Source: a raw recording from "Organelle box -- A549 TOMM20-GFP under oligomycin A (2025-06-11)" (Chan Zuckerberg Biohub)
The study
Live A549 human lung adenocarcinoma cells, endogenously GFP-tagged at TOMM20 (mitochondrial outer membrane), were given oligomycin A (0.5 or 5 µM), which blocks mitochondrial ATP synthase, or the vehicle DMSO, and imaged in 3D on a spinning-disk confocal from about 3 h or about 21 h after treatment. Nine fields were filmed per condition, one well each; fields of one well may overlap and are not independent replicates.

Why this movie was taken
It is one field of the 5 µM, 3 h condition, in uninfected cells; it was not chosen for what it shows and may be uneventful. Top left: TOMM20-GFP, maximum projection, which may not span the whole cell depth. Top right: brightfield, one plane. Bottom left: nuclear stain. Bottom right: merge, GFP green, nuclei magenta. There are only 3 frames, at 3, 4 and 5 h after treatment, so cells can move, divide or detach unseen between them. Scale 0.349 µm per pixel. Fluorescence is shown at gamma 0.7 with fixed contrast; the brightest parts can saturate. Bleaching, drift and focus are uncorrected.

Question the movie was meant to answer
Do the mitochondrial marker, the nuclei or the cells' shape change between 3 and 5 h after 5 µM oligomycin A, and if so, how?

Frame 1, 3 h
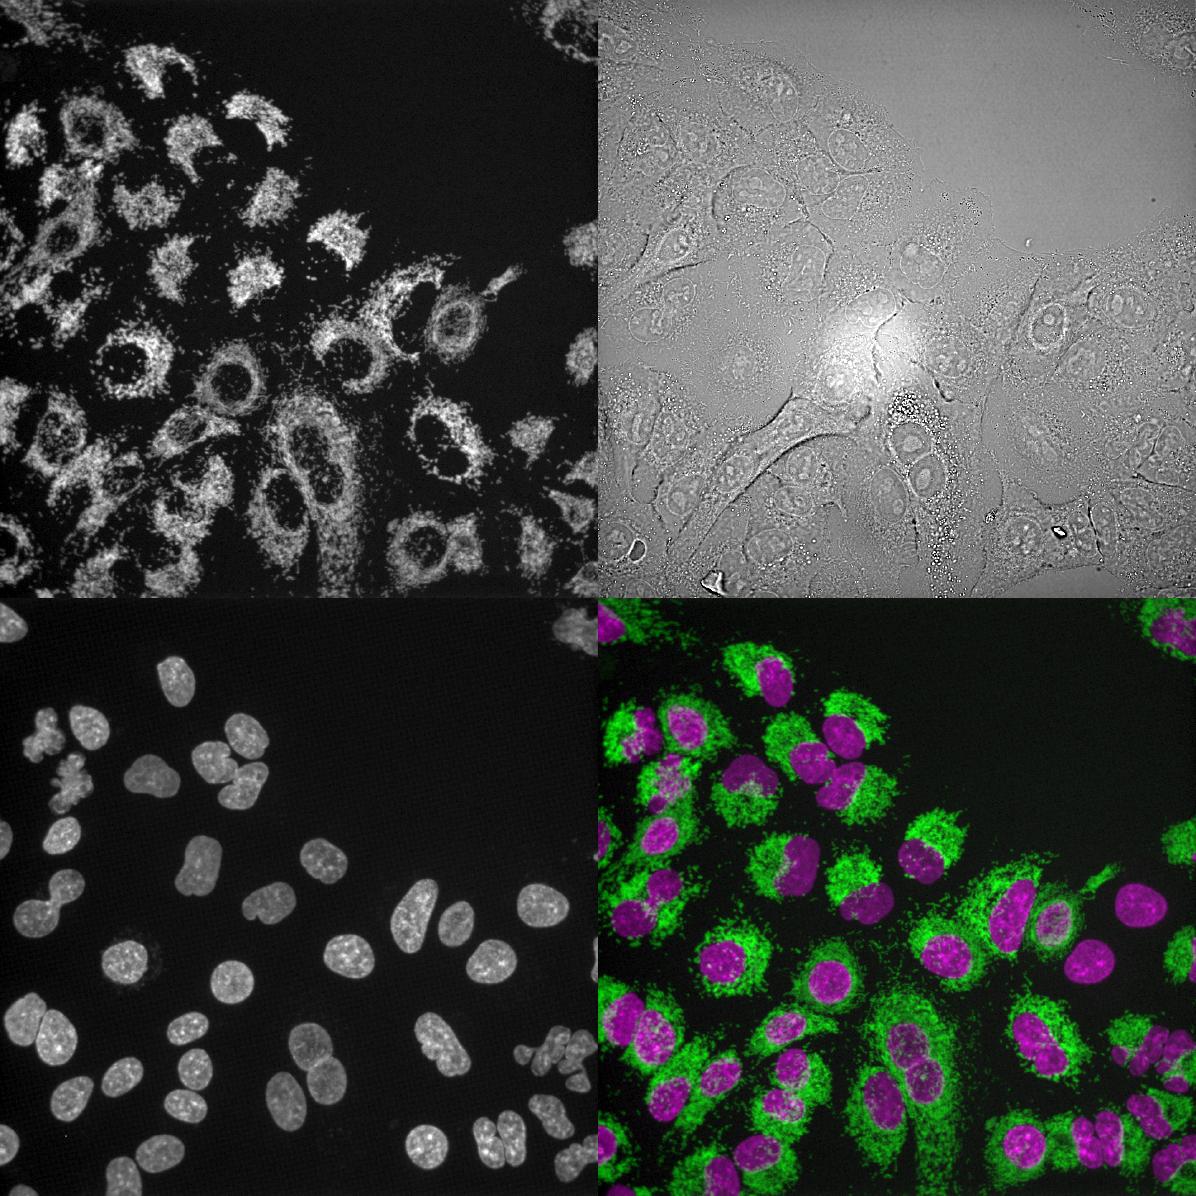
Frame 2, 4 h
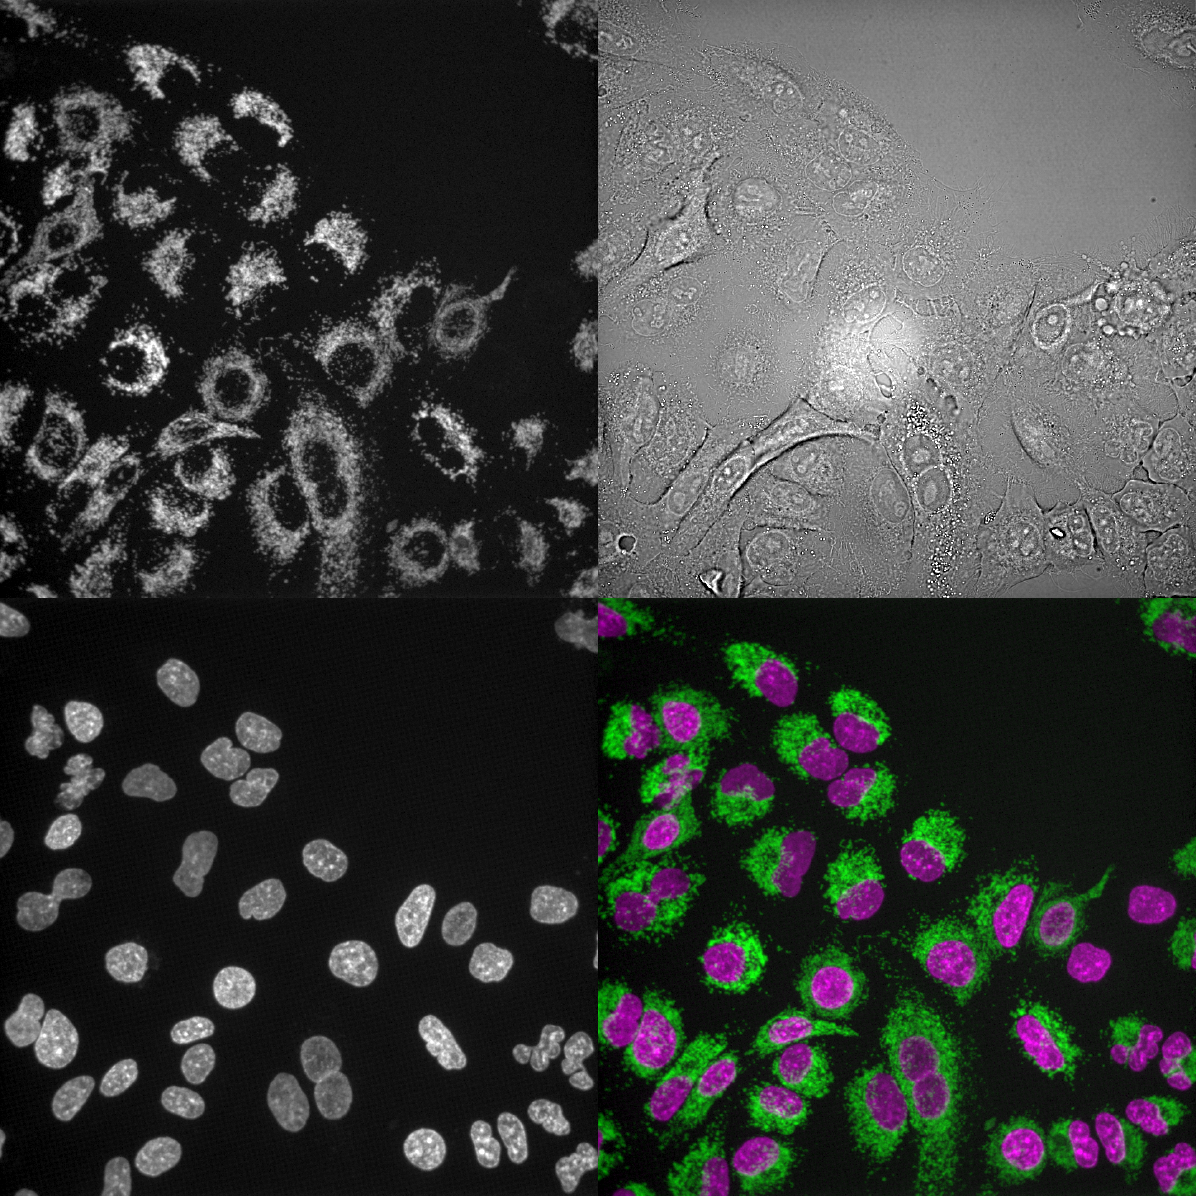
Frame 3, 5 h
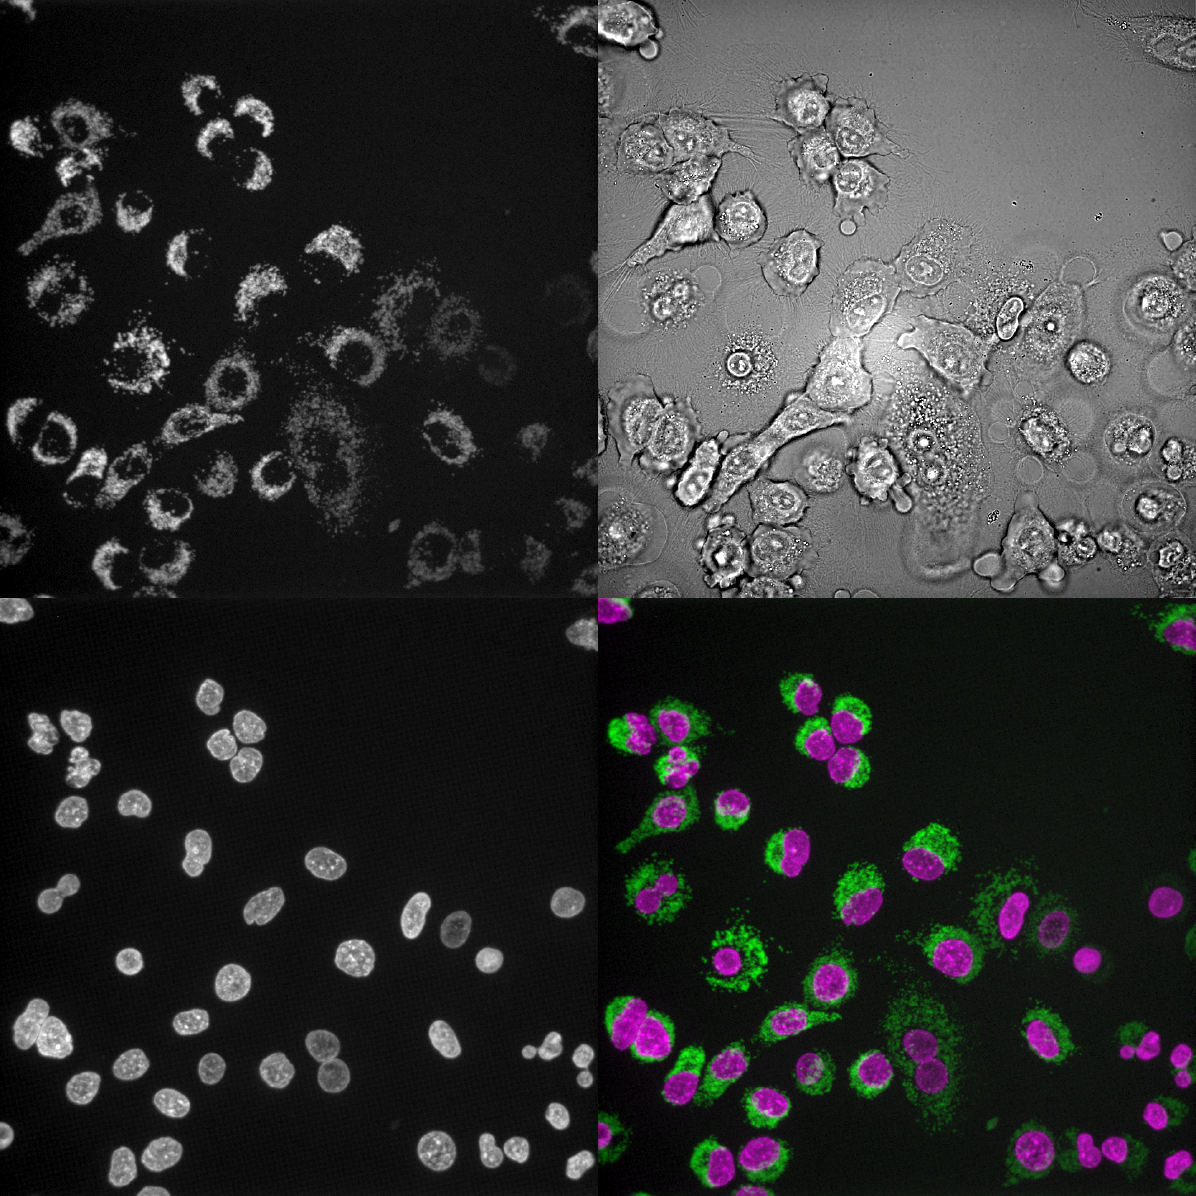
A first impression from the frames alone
Neighbouring cells fail in two ways: compact with bright mitochondria, or ballooned with weak mitochondrial signal. Seen: by 5 h the upper-edge cells pull in, leave retraction fibres and pack bright TOMM20-GFP into crescents, while many others carry large clear balloons around a granular body with weaker GFP. Notes: vehicle cells contract too, but show no such crowd of balloons. Known: actomyosin contraction needs ATP, and blocking ATP synthase makes cells depend on glycolysis. Inference: the two forms may separate cells with enough glycolytic ATP to hold cortex and volume from cells without it. Contraction could also be an earlier stage of one sequence.

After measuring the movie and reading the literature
Double exposure partly explains dim, ballooned cells
By 5 hours of oligomycin these lung cancer cells end up either shrunken or ballooned, and 7 of 8 clearly scored cells in a strip the microscope photographed twice per round had ballooned against 5 of 28 outside it, so extra light explains part of the dimming and may favour ballooning, while the energy explanation is untested.

First, what is missing: no field was filmed once only, no ATP, volume or death marker exists, frames are hourly, and each condition is one well. Cause is therefore untested; shapes and bleaching are seen.

The two forms are there. At 3 and 4 h the sheet is almost all flat. At 5 h upper-edge cells have pulled in, left retraction fibres and gathered GFP into crescents, while right, lower-right and some left cells carry clear balloons. Of 40 cells I scored, unblinded, 12 were ballooned, 24 compact and 4 ambiguous. The other three 5 µM fields of this well show both forms; the single vehicle and 0.5 µM fields show no balloon crowd.

The first reader could not see that the right and lower-right region was photographed twice each round. It registers onto field 000000 with nuclear correlation near 0.98, and GFP there fell to 0.66 by 4 h against 0.82 elsewhere; 0.82 squared is 0.67. Extra bleaching in that strip is shown.

Bleaching is not the whole dimming. Relative to 3 h, peak GFP was 0.89 in compact once-lit cells, 0.52 in ballooned once-lit cells and 0.33 in ballooned twice-lit cells. So shape and dose each carry a drop. The maximum projection may not span a swollen cell, and contraction packs mitochondria, so either could make the shape-linked part; loss of TOMM20 is not shown.

Light also tracks shape. In the overlap 7 of 8 clear cells ballooned, outside 5 of 28; moving the border or counting ambiguous cells as compact weakens this to p=0.03. Field 001002 gives 9 of 12 against 6 of 25 in a bleached corner chosen after the fact. Against this, about 14 of 23 clear cells ballooned in 001001 without strong early bleaching, and within either zone of 001002 early GFP loss does not separate the shapes. A bleached vehicle strip had 0 balloons in 6 cells, which speaks against light alone but is few cells.

I infer, at about even odds, that ATP-synthase block and imaging light combine, ballooning being the severe response. Energy-starved cells are known to swell and bleb (PMC3513597), and light dose is known to set the form of death (PMC2363631). The glycolytic explanation remains possible: something other than dose sorts once-lit neighbours. Yet glioma cells with glucose kept their ATP under oligomycin (PMC6255871). Whether contraction comes first cannot be told.

The record reports no result and no paper was found. The firm outcome is a warning: fields here can overlap, and cells in the overlap get extra light.

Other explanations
1. Two fates set by glycolytic ATP (first reader): about 20%. For: shapes mix within a dose zone, and ballooned cells dim more at equal early bleaching. Against: no ATP readout; zone explains part of the pattern.
2. One sequence, contraction with small blebs then ballooning: about 40%, compatible with the leading account. For: compact cells with small blebs (8, 35, 43, 47 in main) look intermediate. Against: hourly frames show no cell in both states.
3. Light dose alone: about 8%. Against: 0 of 6 in the vehicle strip, once-lit balloons at 5 µM.
4. Oligomycin alone, with position coincidental: about 15%. For: 001001. Against: 7 of 8 in the overlap.
5. Late well-wide change (medium, temperature): about 10%. The abrupt 4-5 h change in vehicle fits; it does not predict the overlap boundary.
6. Projection: ballooned cells may lift mitochondria out of the stack or spread them, and contraction packs them into brighter peaks. Could produce the shape-linked GFP difference, in whole or part; not separable here. It cannot produce the brightfield shapes, which are one plane.
7. Density or sheet edge: not excluded.
Not mutually exclusive; figures do not sum to 100.

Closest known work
Nearest: PMC3513597 (opened, passages), review: severe ATP depletion disrupts the cytoskeleton and swelling drives blebbing and rupture; azide gives oncotic blebs in astrocytes. Same: energy poison and blebs. Differs: no oligomycin in A549, no imaging dose.
PMC2363631 (opened, passages): apoptosis or necrosis after photodynamic treatment depends on light dose and cell type. Same: dose sets form of death. Differs: a photosensitiser (ALA), no ATP-synthase block.
PMC11567556 (opened, passages): imaging light harms intestinal organoids in a dose-dependent way. Same: imaging dose as cause. Differs: no oligomycin, no two shapes.
PMC6255871 (opened, passages): oligomycin did not significantly lower ATP in two glioma lines with glucose. Bears on the glycolysis idea; minutes, other cells.
Abstracts only: PMC8161535, PMC8718804, PMC12738901, PMC11853634, phototoxicity; PMC8425930, light-activated oncosis.
Left as new: only the suggestion that doubled imaging exposure favours ballooning in oligomycin-treated A549 cells, and the warning about overlapping fields in this archive.

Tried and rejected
"Dimming is mostly bleaching": rejected for single cells, since shape carries a similar peak drop. In 001002 ballooned cells also kept less peak GFP within the same zone (0.32 against 0.47, p=0.04, and 0.50 against 0.85, p=0.09).
Registration of main to 001001 and 001002: offsets shifted or correlation was low; no overlap claimed.
Nuclear stain as dose meter: main overlap rose 0.318 to 0.395 by 4 h against 0.294 to 0.317, vehicle strip 0.148 to 0.419, but 001002 was unclear.
Counts in other fields are by eye and unblinded; cells hard to class were left out (lifted, granular or cut cells), which could bias them.
Summed GFP by territory is noisy because neighbours cross borders.

